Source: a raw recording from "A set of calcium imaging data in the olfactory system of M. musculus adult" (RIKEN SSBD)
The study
In vivo two-photon GCaMP imaging of the adult mouse olfactory system, from sensory neurons to mitral/tufted cells, comparing activity during nasal airflow (natural breathing, artificial sniffing or continuous flow) and during odors at several dilutions.

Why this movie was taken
It is one trial of a concentration series with guaiacol and acetophenone; this one is labelled guaiacol 1:300 (inferred from 'Gua300'). It was not chosen for what it shows and may be uneventful. The mouse is tracheotomized, with artificial sniffing at one cycle per 0.6 s (inferred). GCaMP3 reports calcium in mitral/tufted cells, probably dendrites in glomeruli (inferred). Both panels show the same 509 x 24 µm strip, 0.66 µm per pixel. Top: gray fluorescence. Bottom: dF/F against the mean of 48-53 s, blurred by 4 µm: black no change, red +30%, yellow +80%, white +150% or more, blue -25%, cyan -50%. There are 207 frames, 0.106 s apart, each the mean of 3 scans, covering 48.0-69.8 s of a 73 s recording. Odor onset is not recorded; about 55 s is inferred from other sampled trials in the series. Motion, bleaching and detector offset are uncorrected.

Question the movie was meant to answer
Does calcium in this strip change around the odor presentation, and if so where, when and in which direction?

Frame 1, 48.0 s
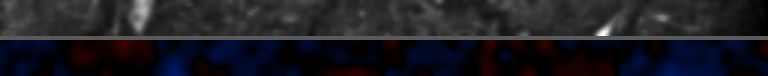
The mitral/tufted cells in this strip of olfactory bulb are at rest before the odor, with no glomerulus-sized patch standing out. Calcium sits slightly above the baseline mean in some places and slightly below in others. Because this frame belongs to the 48-53 s baseline, small deviations are expected, and sniff-locked activity, shot noise or tissue motion could each produce them.

These cells are the bulb's output neurons. Each usually sends one apical dendrite into a glomerulus, where axons of sensory neurons sharing one odorant receptor release glutamate onto it. Periglomerular and short-axon cells shape that input, and granule cells inhibit the lateral dendrites deeper down. GCaMP3 reports calcium entering during synaptic drive and spiking, with a lag, so it follows firing only indirectly. The dim, mottled fluorescence is probably dendritic neuropil, and the two bright tapering profiles are probably thick dendrites or parts of cell bodies with more indicator. Neither brightness nor shape shows that they are more active.

The tracheotomy separates breathing from nasal airflow, so the imposed sniff alone paces odor delivery. Airflow itself can drive sensory neurons, which are mechanosensitive in other work. The test is whether guaiacol excites some glomeruli, suppresses ongoing activity in others, or leaves this strip unchanged.

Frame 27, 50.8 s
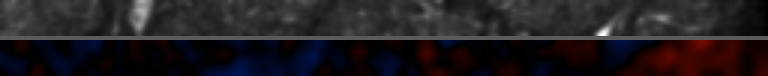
The mitral/tufted cells are still in their pre-odor state, but their calcium swings with every sniff instead of holding flat. Tissue at the far end and beyond the blunt process crests near 48.2, 48.8, 49.4, 50.0 and 50.5 s, about 5-12% above the baseline mean, and sinks as much as 4-8% below it in between. That spacing is the imposed 0.6 s sniff. The stretch beyond the slanted process swings by about 5% and crests slightly later, so it is still raised at 50.7 s while its neighbours already fall. The stretch before the slanted process barely swings.

Air drawn over the epithelium probably drives this, with sensory neurons exciting the glomeruli on each sniff. In other work, airflow excites sensory axons in about half of all glomeruli, by different amounts (PMC13116878). The uneven participation here fits that and argues against a uniform brightness change. The tissue hardly moves sideways with the sniff, though a small change in depth remains possible. An odor response must outlast or exceed these swings.

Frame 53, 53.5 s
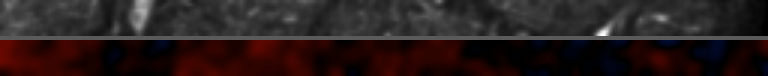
The mitral/tufted cells keep following the sniff around rest, without a sustained response. Beyond the blunt process calcium crests near 51.2, 51.7, 52.3, 53.0 and 53.5 s, mostly 2-9% above baseline, and falls 3-8% below it between crests. The far end follows in step but sags from 51.4 to 52.8 s, so its crests stay near or just above baseline there. This slow sag on top of the 0.6 s rhythm could be drifting network activity or slight movement.

The stretch beyond the slanted process misses one cycle: it stays slightly below baseline at 51.7 s while the tissue beyond the blunt process crests, then rejoins at 52.4 s. A glomerulus can therefore drop out of a sniff that still drives its neighbours, which favors separate receptor input over whole-strip movement. The stretch before the slanted process stays within about 2% of its mean throughout. The rise at 53.0-53.5 s precedes the inferred onset near 55 s and is no larger than earlier sniff swings, so it probably is not guaiacol.

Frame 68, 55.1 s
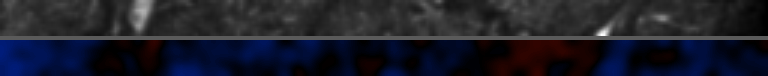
The mitral/tufted cells show no sustained odor response yet, and the sniff rhythm continues unchanged. Beyond the blunt process calcium crests at 53.5, 54.1 and 54.8 s, about 7-9% above baseline, and sinks to about 5-6% below it at 53.9, 54.5 and 55.1 s. The stretch beyond the slanted process moves with it, slightly late. The fall from crest to trough takes about 0.3 s. GCaMP3 can follow that: its calcium unbinds at about 5 per second at 37 °C in vitro (PMC4630588). A focus shift is therefore not required, though it cannot be ruled out.

One stretch just before the slanted process, roughly 70 µm long and so glomerulus-sized, departs from this. It barely swung with the sniff until now, and it is mildly raised at 55.1 s while its neighbours are at their trough. Guaiacol may be starting to drive local input there, near the inferred onset, but one weak rise is not yet a response; persistence over the next sniffs would decide.

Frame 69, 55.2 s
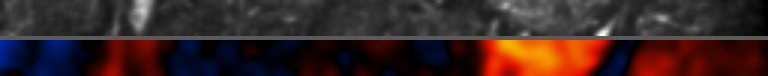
The mitral/tufted dendrites in one probable glomerulus have just been strongly excited, most likely by the first sniff to carry effective guaiacol. The stretch before the slanted process, about 80 µm long, jumps from a mild rise to roughly 40-75% above baseline within about 0.1 s. Its fluorescence brightens too, bringing out fine, mottled structure that is probably the dendritic tuft. No earlier swing was this large, and the sharp edges, with near-baseline tissue next door, argue against a focus shift.

Such a fast, confined rise suggests that sensory neurons sharing one receptor fired nearly together, releasing glutamate that depolarized the tuft and let calcium in through NMDA receptors and voltage-gated channels. The tissue beyond the slanted process rises more weakly, perhaps a second, less sensitive glomerulus, while a narrow band between them stays slightly below baseline. The faint rise at 55.1 s was therefore probably the leading edge of this response. Whether it persists remains to be seen.

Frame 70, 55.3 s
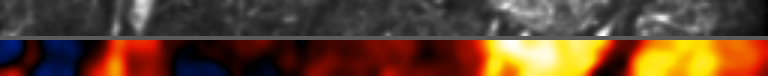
The guaiacol response has grown and now involves a second probable glomerulus. In the first, mitral/tufted dendrites climb to about 80-150% above baseline. Beyond the slanted process, a stretch about 55 µm long leaps from about 12% to roughly 70-100%, and its mottled tuft brightens too, so my earlier view of it as weakly driven was premature: it lagged by about 0.1 s. The dim tissue past it reaches about 50%, though low baseline fluorescence inflates that figure.

The band along the slanted process rises only to about 15%, so the two tufts probably receive separate receptor input within the same sniff. The lag could reflect lower receptor affinity or later odor arrival at those sensory neurons; this stretch also crested slightly late in the sniff before the odor. GCaMP3's nonlinear response could exaggerate it.

The slim process beside the blunt one reaches about 45%, after a first rise to about 14% at 55.2 s, so a dendrite there is probably driven in the same sniff. The middle rises slightly, and the far end remains slightly low.

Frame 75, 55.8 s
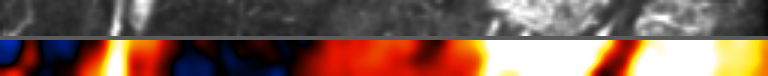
The odor drive now persists and spreads to more mitral/tufted elements. In the first glomerulus, dendritic calcium passes 150% above baseline by about 55.5 s, where the scale saturates, and the tuft itself is still brightening at 55.8 s. The second climbs to roughly 100-120% at 55.4 s, holds for about 0.2 s, then rises again at 55.7-55.8 s to mostly above 150%. That second step comes about half a second after the first jump, so a second odor-laden sniff probably adds calcium before GCaMP3 has decayed.

A third stretch, about 110 µm long with a less excited gap inside it, rises to about 25-40%, perhaps a weakly driven glomerulus or tissue partly out of focus. Beyond it, tissue stays near or slightly below baseline. Its usual sniff crest at 55.3 s reaches only about 2%, against 7-9% in the sniffs just before, a first hint that the odor flattens the ongoing swing there.

The slim process climbs to about 130% and brightens several-fold along its length, so it is probably an active dendrite; movement this small could not do it.

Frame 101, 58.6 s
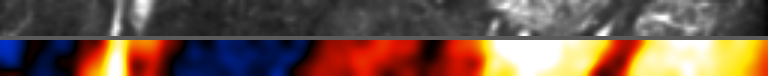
The glomerular excitation settles into a plateau that is renewed on every sniff. The second glomerulus sinks to about 125-140% at 56.3, 56.9, 57.4, 58.0 and 58.6 s and returns to 150% or more in between, a 0.6 s rhythm. The first ripples too: its brightness peaks near 55.9 s, at roughly 220% above baseline, then sags by about a third by 58.6 s, beyond what the saturated scale shows. The second holds steadier peaks. Receptor adaptation or presynaptic inhibition of sensory terminals could produce the sag in the first; a falling odor supply should have affected both.

The third stretch holds at about 25-35%, and the slim process stays near 130-140%.

Over about 85 µm beyond the blunt process, calcium stays about 5% below baseline, near the trough of the pre-odor swings, and its sniff swing shrinks to about a third of its former size. The far end does the same. Sniffing clearly continues, so odor probably suppresses airflow-driven activity there, through weaker sensory input or local inhibition. Bleaching or slow focus drift would not flatten the rhythm.

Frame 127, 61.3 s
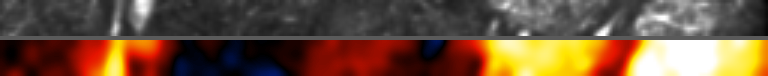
The two excited glomeruli now part ways: drive to the first is fading while the second is still fully re-excited. Both keep rising and falling with the 0.6 s sniff until about 60.9 s. The first then drops from about 130% to 95% within 0.2 s, pauses near 95% at 61.3 s as the next sniff adds only a little, and is clearly losing input. The second falls to about 105-120% at 59.9, 60.4 and 61.0 s but recovers to nearly 150% or above after each, including 61.3 s. If guaiacol is now leaving the nose, the first glomerulus's receptor may lose occupancy sooner; stronger adaptation or presynaptic inhibition there would also fit.

The slim process weakens to about 85% and the third stretch to about 15%, in keeping with falling drive.

The tissue beyond the blunt process stays about 4-9% below baseline with only small swings until 61.0 s, then returns to baseline at 61.3 s. The far end rises to about 7% above it at the same moment, its highest crest since the odor began. The sniff swing may be returning there as suppression lifts with the falling drive.

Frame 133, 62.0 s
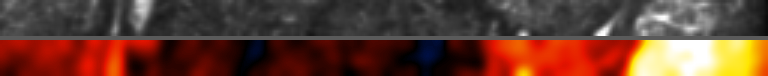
The first glomerulus is losing its drive while the second keeps receiving it. Dendritic calcium in the first falls smoothly from about 95% to about 35% above baseline in 0.7 s, fast enough to be mostly calcium clearance and GCaMP3 decay with little new input. The second dips to about 110% at 61.6 s and rises to nearly 140% at 61.9-62.0 s, about one sniff after its 61.3 s peak, when the first gains nothing. Since the first responded earliest yet fades earliest, my suggestion that the second's lag meant lower affinity is weakened; adaptation, presynaptic inhibition or different odor clearance could explain the order.

The slim process falls to about 40% alongside the first glomerulus, so it probably shares that glomerulus's kind of input, not the second's. The third stretch approaches baseline.

The tissue beyond the blunt process dips to about 8% below baseline at 61.6 s and returns to it at 61.9 s, a swing about twice as large as during the odor. The far end climbs from baseline to about 18%. Sniff-locked activity is therefore coming back there as the odor drive ends, with some rebound at the far end.

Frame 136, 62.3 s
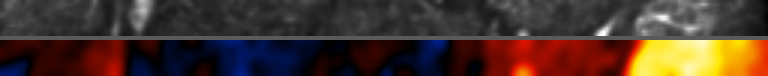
The strip is in a trough between sniffs, with calcium falling almost everywhere at once. In the first glomerulus, mitral/tufted dendrites keep decaying smoothly from about 35% to roughly 20% above baseline, so little new receptor drive arrives. One small spot at the strip's edge, within that glomerulus, lags at about 60%; it is probably a single dendrite or cell body with slower calcium clearance, though edge motion could contribute. The second glomerulus slips from nearly 140% to about 105%, the falling phase after its 61.9 s peak. It remains strongly loaded, and whether it rises again near 62.5 s would test for a further sniff-driven input.

The far end falls from about 18% to 4% within 0.3 s, and the tissue beyond the blunt process sinks about 5% below baseline again. Their shared fall has the size and timing of the pre-odor sniff swings, so the rhythm that was flattened during the odor is back in both places. That return strengthens the case that the odor had suppressed it. The slim process drops to about 20%, still decaying with the first glomerulus.

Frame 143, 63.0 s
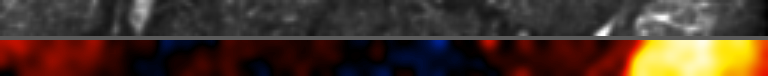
The second glomerulus passes the test set at 62.3 s. Calcium in its mitral/tufted dendrites climbs again to about 130%, above 150% in the core, at 62.5-62.6 s, slips to roughly 90% at 62.8 s and is back to about 115% at 63.0 s. With peaks near 61.3, 61.9 and 62.5 s, this fits the 0.6 s sniff, so each cycle probably still drives its sensory neurons. Each trough is lower than the one before, about 110%, 105% and now 90%, so the drive is beginning to weaken.

The first glomerulus gains no comparable input: its dendrites sink to roughly 8%, and the small lagging spot fades to about 15-20%, consistent with slower clearance.

The far end crests at about 19% at 62.6-62.7 s, falls to 9%, then starts up again, without sinking to baseline. Its sniff swing now rides on a raised level, higher than at any time before the odor, so a rebound after suppression is plausible. The tissue beyond the blunt process swings around baseline in step. Airflow-driven input could cause both swings; the first glomerulus barely joins in, as before the odor, which argues against simple movement.

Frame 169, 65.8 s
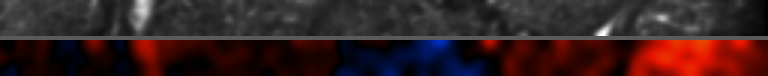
The second glomerulus is now losing its drive steadily, sniff by sniff. Calcium in its dendrites still rises on every cycle, but the crests fall from about 119% above baseline at 63.1 s to 104%, 89%, 68% and then 50% at 65.5 s, and the troughs fall with them from 82% to about 25-30% at 65.8 s. Such regular, shrinking crests suggest that each sniff still brings some input, perhaps from residual guaiacol being cleared over several seconds, rather than a single decay of GCaMP3.

The first glomerulus stays near 5-10%. The small spot that had lagged there has decayed away. A different spot, at its outer border on the opposite edge of the strip, is raised by about 25-40%; separate activity or edge motion could explain it.

The third stretch is back at baseline. Only the narrow gap inside it, the part least excited by the odor, sits about 5% below, darker at its edge; local focus drift or bleaching is as likely as inhibition there. Beyond the blunt process, calcium keeps swinging with the sniff, up to 12-15%. The blunt process's inner flank reaches about 20-25%, probably from a slight sideways shift.

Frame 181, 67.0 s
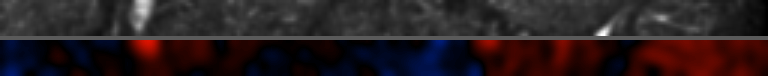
The second glomerulus is still driven on each sniff, ever more weakly. Dendritic calcium climbs to about 40% above baseline at 66.1 s, drops to about 17% at 66.4 s, recovers to 30% at 66.7 s, then sinks to about 11%. These two crests continue the steady decline at one 0.6 s sniff apart and suggest dwindling input, from residual guaiacol or airflow alone.

The tissue beyond the blunt process swings in step, reaching about 17-19% at 66.1 and 66.7 s and returning to within 3% of baseline at 66.4 and 67.0 s, while the first glomerulus changes only between about 5% and 10%. The far end swings too, from about 4% below baseline to 9% above. That uneven participation repeats the pre-odor pattern and favors local sniff-driven input; focus movement could add to it but should not spare the first glomerulus.

The gap inside the third stretch stays slightly depressed while the stretch itself is near baseline, consistent with drift or local inhibition. The spot at the first glomerulus's border holds near 20-25% without following the sniff, which favors a small lasting tissue shift there; the blunt process's flank stays raised too, with a slight sniff ripple.

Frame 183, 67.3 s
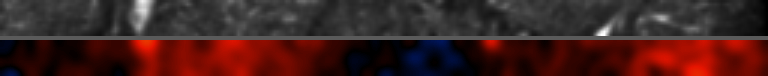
The strip is rising into another sniff-locked upswing, strongest outside the first glomerulus. Beyond the blunt process, mitral/tufted calcium climbs along about 95 µm from near baseline to about 17% within 0.2 s, mostly in the last 0.1 s. The second glomerulus rises from about 11% to 22%, roughly 0.6 s after its previous small peak of 30%, so its crests keep shrinking while the sniff still moves it.

Sniff-driven input fits this timing. The tissue beyond the blunt process was not excited by guaiacol and swung similarly before it, so airflow-related activity is likelier there than residual odor. Rebound from inhibition could raise it somewhat, since its crests are now higher than before the odor, but is not needed for the rhythm. The first glomerulus stays near 6-7%, and the gap inside the third stretch remains below baseline, so a uniform brightness change cannot explain the pattern. No obvious sideways shift accompanies it, but a slight focus or tilt change could still contribute; a fall within the next few tenths of a second would support another transient swing.

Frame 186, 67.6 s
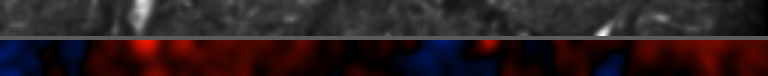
The upswing proves transient, as predicted: mitral/tufted calcium crests at about 67.4 s and then falls almost everywhere by 67.6 s. Beyond the blunt process it reaches about 20%, then drops to about 8%. The second glomerulus follows, from about 23% to roughly 7%. This crest comes one 0.6 s sniff after the last, so each sniff probably still gives a brief push, through airflow or, in the second glomerulus, residual guaiacol.

The first glomerulus changes only from about 7% to 2%, the far end sinks to about 3% below baseline, and a small patch beside the slanted process goes slightly negative. The fall takes about 0.2-0.3 s, the same as in the pre-odor swings, and GCaMP3 can follow a change that fast. The pattern is therefore the ordinary sniff cycle, with the strongest swing where airflow input was already strong; a small focus change could add to it.

The gap inside the third stretch remains slightly depressed, and the spots at the blunt process and the first glomerulus's border stay raised, still favoring slow tissue shift there.

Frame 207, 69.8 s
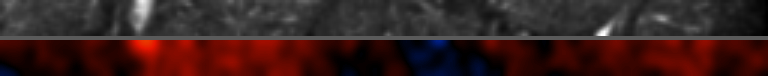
The strip has returned to its sniff-locked swings without the sustained guaiacol response. Beyond the blunt process, mitral/tufted calcium crests at about 17-19% at 67.9, 68.5, 69.2 and 69.7 s, every 0.6 s, and sinks to 1-3% between crests. The second glomerulus joins in, with crests of only 12-17% and troughs near 1-4%. Its swing has shrunk to the size it had before the odor, so residual guaiacol is no longer needed; airflow-driven input would suffice.

The first glomerulus stays between about 3% and 10% and barely follows, as before the odor. Two glomeruli side by side thus differ in how strongly airflow moves them, which favors local input over focus movement.

The third stretch ends at baseline; only the gap inside it stays a few percent low, probably from drift or bleaching. The trial's clear results are excitation of two probable glomeruli, strong and sustained but ending earlier in the first, and a flattening of the sniff swing in the tissue beyond the blunt process and at the far end for as long as the odor drive lasted. The second probably reflects suppression, because the rhythm came back when the drive ended.

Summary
Mitral/tufted cells, the olfactory bulb's output neurons, usually each send one apical dendrite into a glomerulus, where axons of sensory neurons sharing one receptor excite it. GCaMP3 reports the resulting calcium with a lag. Before the odor (48-55 s), calcium swung by about 5-6% around rest on every 0.6 s sniff along much of the strip. At 55.1-55.2 s one probable glomerulus, just before the slanted process, jumped to 40-75% above baseline; a second, beyond that process, followed about 0.1 s later. Both passed 150% by 55.8 s and rippled with each sniff, so receptor input was renewed. The first sagged from about 56 s, dropped after 60.9 s and was near 8% by 63.0 s. The second kept following every sniff, with crests shrinking steadily from 119% at 63.1 s to 30% at 66.7 s. A slim process, probably a dendrite, rose and fell with the first glomerulus. Meanwhile the tissue beyond the blunt process and at the far end lost most of its sniff swing until about 61 s, then regained it.

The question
Yes. Calcium clearly rises in two probable glomeruli flanking the slanted process, near the inferred onset: 55.2 s shows the first excited and the second weakly rising, and 61.3 s shows both raised, the first already fading. At 65.8 s only the second remains clearly raised; by 69.8 s both are close to baseline. The slim process also rises, and a third stretch reaches about 25-40% (55.8-58.6 s). Suppression is probable: beyond the blunt process and at the far end, calcium sits 3-5% below baseline during the odor and the sniff swing shrinks to about a third. The same flattening occurs in four other trials of the series, including acetophenone, so it is reproducible but not specific to guaiacol. Peak sizes are hidden by saturation. Without recorded odor timing or a blank trial, exact latency remains uncertain.

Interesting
1. The glomerulus that responds first also stops first, while its neighbour keeps following sniffs for about 5 s more. This depends on dose: at 1:100 the second stays excited to the end of the recording, and at 1:2700 and 1:8100 both stop together near 62 s. Lingering guaiacol acting on a more sensitive receptor in the second glomerulus is therefore likelier than adaptation of the first alone. Record odor concentration in the nose and image sensory terminals.

2. Odor flattens the sniff-locked swing in tissue it does not excite, and the swing returns as the odor drive ends. Focus movement should not stop with the odor, so this is probably neural. In other work, suppressed mitral/tufted calcium nearly always came with suppressed glutamate input (PMC8059884), so weaker sensory input is as likely as local inhibition. Image glutamate and calcium together, and block GABA-B receptors.

3. Before the odor the second glomerulus swings by about 5% with the sniff and the first by less than 1%, so airflow sensitivity probably differs between neighbours. During guaiacol the second crests about 0.07 s before the first in each sniff, whereas with acetophenone it crests later. Timing within the sniff may thus carry odor identity. I am moderately sure, because frames are 0.1 s apart; faster imaging with varied or stopped airflow would test it.

